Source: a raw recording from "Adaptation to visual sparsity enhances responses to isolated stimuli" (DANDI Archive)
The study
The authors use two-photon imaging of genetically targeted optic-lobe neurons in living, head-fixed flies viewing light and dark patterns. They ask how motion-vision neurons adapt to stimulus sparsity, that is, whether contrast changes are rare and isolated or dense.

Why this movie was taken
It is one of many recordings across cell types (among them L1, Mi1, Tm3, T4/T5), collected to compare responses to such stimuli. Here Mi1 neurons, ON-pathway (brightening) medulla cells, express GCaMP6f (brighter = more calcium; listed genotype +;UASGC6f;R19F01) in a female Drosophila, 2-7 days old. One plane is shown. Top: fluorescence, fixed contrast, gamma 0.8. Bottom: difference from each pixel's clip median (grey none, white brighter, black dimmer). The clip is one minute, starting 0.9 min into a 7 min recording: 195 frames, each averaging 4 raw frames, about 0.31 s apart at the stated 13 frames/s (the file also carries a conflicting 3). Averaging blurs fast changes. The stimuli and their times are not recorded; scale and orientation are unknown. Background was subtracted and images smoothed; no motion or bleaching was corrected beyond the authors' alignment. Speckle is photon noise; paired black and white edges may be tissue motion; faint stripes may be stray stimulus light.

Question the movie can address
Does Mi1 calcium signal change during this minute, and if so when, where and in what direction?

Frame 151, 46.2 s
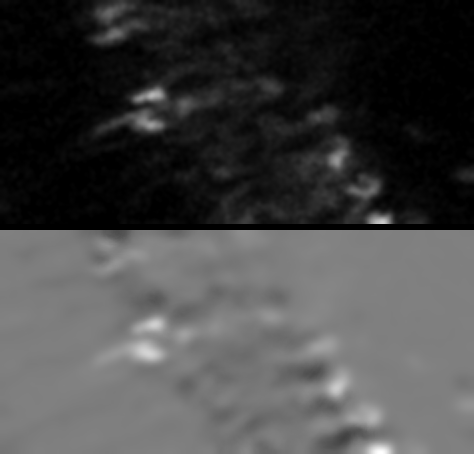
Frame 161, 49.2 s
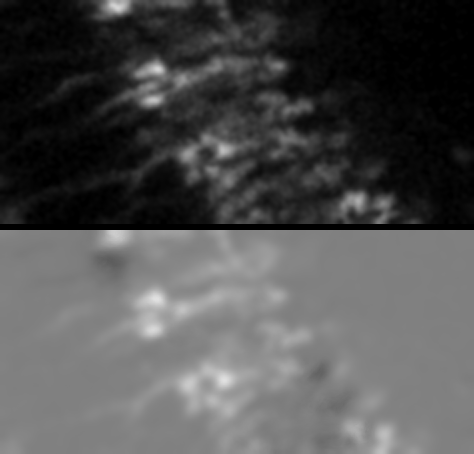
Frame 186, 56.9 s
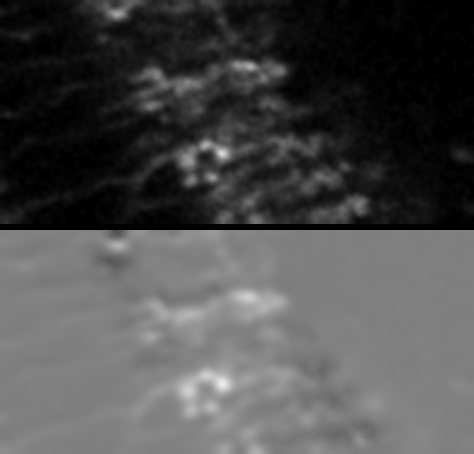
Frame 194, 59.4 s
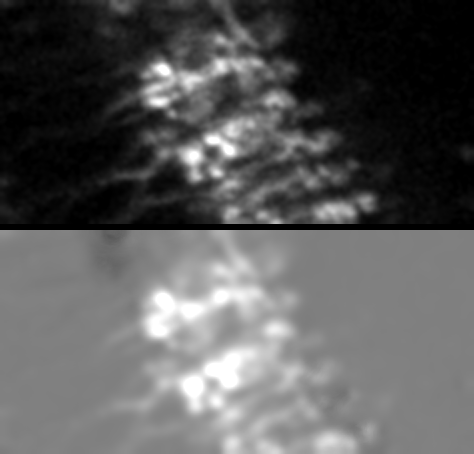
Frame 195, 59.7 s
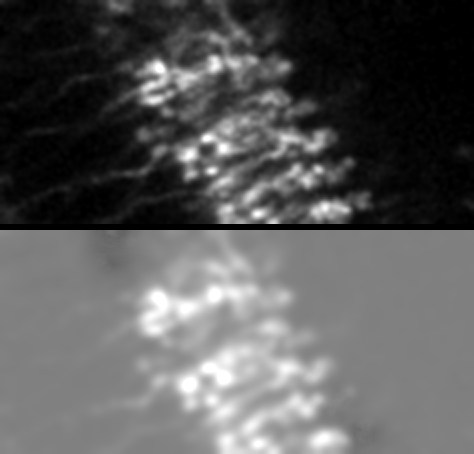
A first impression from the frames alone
Mi1 calcium switches from brief shared rises to a raised state lasting at least 10 s. Frames: the earlier broad rises fade within about 1-2 s, but after 49.2-49.8 s the band stays near 1.7 times its earlier level until the clip ends. Similar views at 44.6 and 56.0 s differ about twofold in brightness, so focus alone is a poor explanation. No clear run-down is visible over these 10 s. Inference: visual drive became denser or longer, and Mi1 keeps responding instead of adapting fully. An intrinsic change of state, or the better stability of the tissue, could contribute.

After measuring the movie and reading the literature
Fly visual neurons follow a stimulus switch
In this fly, Mi1 calcium goes from brief pulses to a raised level at 49 s, most likely because the visual display moved to the next part of its programme: one other fly makes the same switch about one second later in its own recording.

What cannot be tested comes first: there is no stimulus log, no red marker, and only one minute of each recording. The cause of this change is inferred.

Mi1 neurons signal brightening, one cell per medulla column. The first reader saw calcium pass from brief shared rises to a raised level at 49 s. The pixels agree. The band mean goes from a median of 965 to 1707 raw units, and 32 of 35 late frames are brighter than every early frame between sweeps. Of 70 blocks of tissue, 59 have a raised median, but only 19 are raised in every frame. Earlier excursions last at most 1.5 s, the last one 10.8 s.

Focus needed care, because the tissue wobbles before 49 s and is steady afterwards. Compared with early frames showing nearly the same view, 33 of 33 matchable late frames are still more than 1.3 times brighter, although a few single matches show no rise. Focus may add to the change but does not make it. Averaging four raw frames cannot create a 10 s rise; the excerpt does hide its end.

The best evidence on cause is another fly. Mi1 recording 839 has the same length. On recording time, its four overlapping sweeps come 0.8-1.1 s after those of the main movie and its switch 1.3 s after. It hardly moves. Its raised level lasts about 30 s, returns to baseline, and a stronger epoch follows. Two flies switching at the same programme time point to the display. Against this, a circular-shift test gave p=0.07, only two flies cover this time, and a third, 685, has a 14 s raised stretch while its sweeps continue. I put stimulus locking at about 0.90.

In 839 the early rises travel along the band and reverse direction each time (3 of 3), as a sweeping edge would cause; 685 mostly agrees, and the main movie does not settle it. In 839 single patches flare at different times during the raised level (block CV 0.10 to 0.38), which suggests local stimulation. In the main movie, motion before the switch makes this comparison uninformative.

So a change of visual drive is well supported, but denser stimulation is a guess and failure to adapt is untested. Sustained Mi1 calcium during light is in print (PMC13211874), and the source abstract concerns responses to different stimulus blocks. This is an ordinary, probably stimulus-locked transition; what it adds is protocol timing.

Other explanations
1. Intrinsic or behavioural change of state (about 6% as main cause). For: tissue motion drops at the same moment in the main movie; 685 has a 14 s raised stretch with sweeps continuing. Against: 839 switches at the same programme time with steady tissue throughout (shift SD at most 0.5 px).
2. Focus or motion (about 3% as main cause). For: wobble before 49 s, r=0.47 between view and brightness, and a few matches near x1.0. Against: 33 of 33 matchable late frames remain above 1.3x; 839 repeats the switch without motion. It may account for part of x1.77.
3. Stray stimulus light (<1%). The dark region is 9.4 before and 9.7 after, but background was subtracted per frame, so this is a weak test; the gain following arbors and fibres is the better evidence.
4. A uniform sustained light step producing the known Mi1 plateau (about 15%; also stimulus-locked). For: broad onset at 49.2-49.8 s in the main movie, where column flicker is not shown. Against: patchy, asynchronous activity in 839.
5. Incomplete adaptation of Mi1: untested, because the drive is unknown.

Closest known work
Nearest paper opened: PMC13211874 (passages). Mi1 with GCaMP6f gives a transient then a sustained plateau to full-field light and returns to baseline at light off; it also used a 500 s ternary noise-bar stimulus. Same: cell, indicator, sustained calcium during continuing light. Different: known stimuli; the passages read describe no passage from sweeps to a block. What is left as new: only the timing of this switch in two recordings, a fact about the protocol.
Source paper (dandiset 001205): abstract only, through the record.
PMC8371135 (not opened, abstract): inputs to T5, not Mi1.
PMC4443275 and PMC3810598 (not opened, abstracts): octopamine and state change responses of motion-sensitive fly neurons; relevant only to the state rival.

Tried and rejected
- Focus as the full explanation: rejected by matched views.
- Saturation: at most 0.2% of pixels. Stray light: no step in the dark region.
- Movement-linked state as main cause: rejected because of the steady fly 839, not excluded as a contributor.
- Simultaneous full-field flashes as the early stimulus: rejected in 839 (rho -0.99, +0.99, -0.99 in 3 of 3 sweeps) and unlikely in 685 (alternating sign in the last 8 of 10 events); not established in the main movie.
- My own earlier claim that columns of the main movie flicker independently: withdrawn, since between sweeps block CV is higher (0.41) than after the switch (0.30).
- Averaging and processing: each frame averages 4 raw frames (0.31 s), which blurs fast changes but cannot make a 10 s rise; fixed contrast and a clip median cannot make a step in the top panel. Excerpting hides the end of the raised level in the main movie. The conflicting frame rate (3 against 13) would rescale all times in seconds; the match between recordings of equal length holds in raw frames.
- Literature searches gave few relevant open papers.

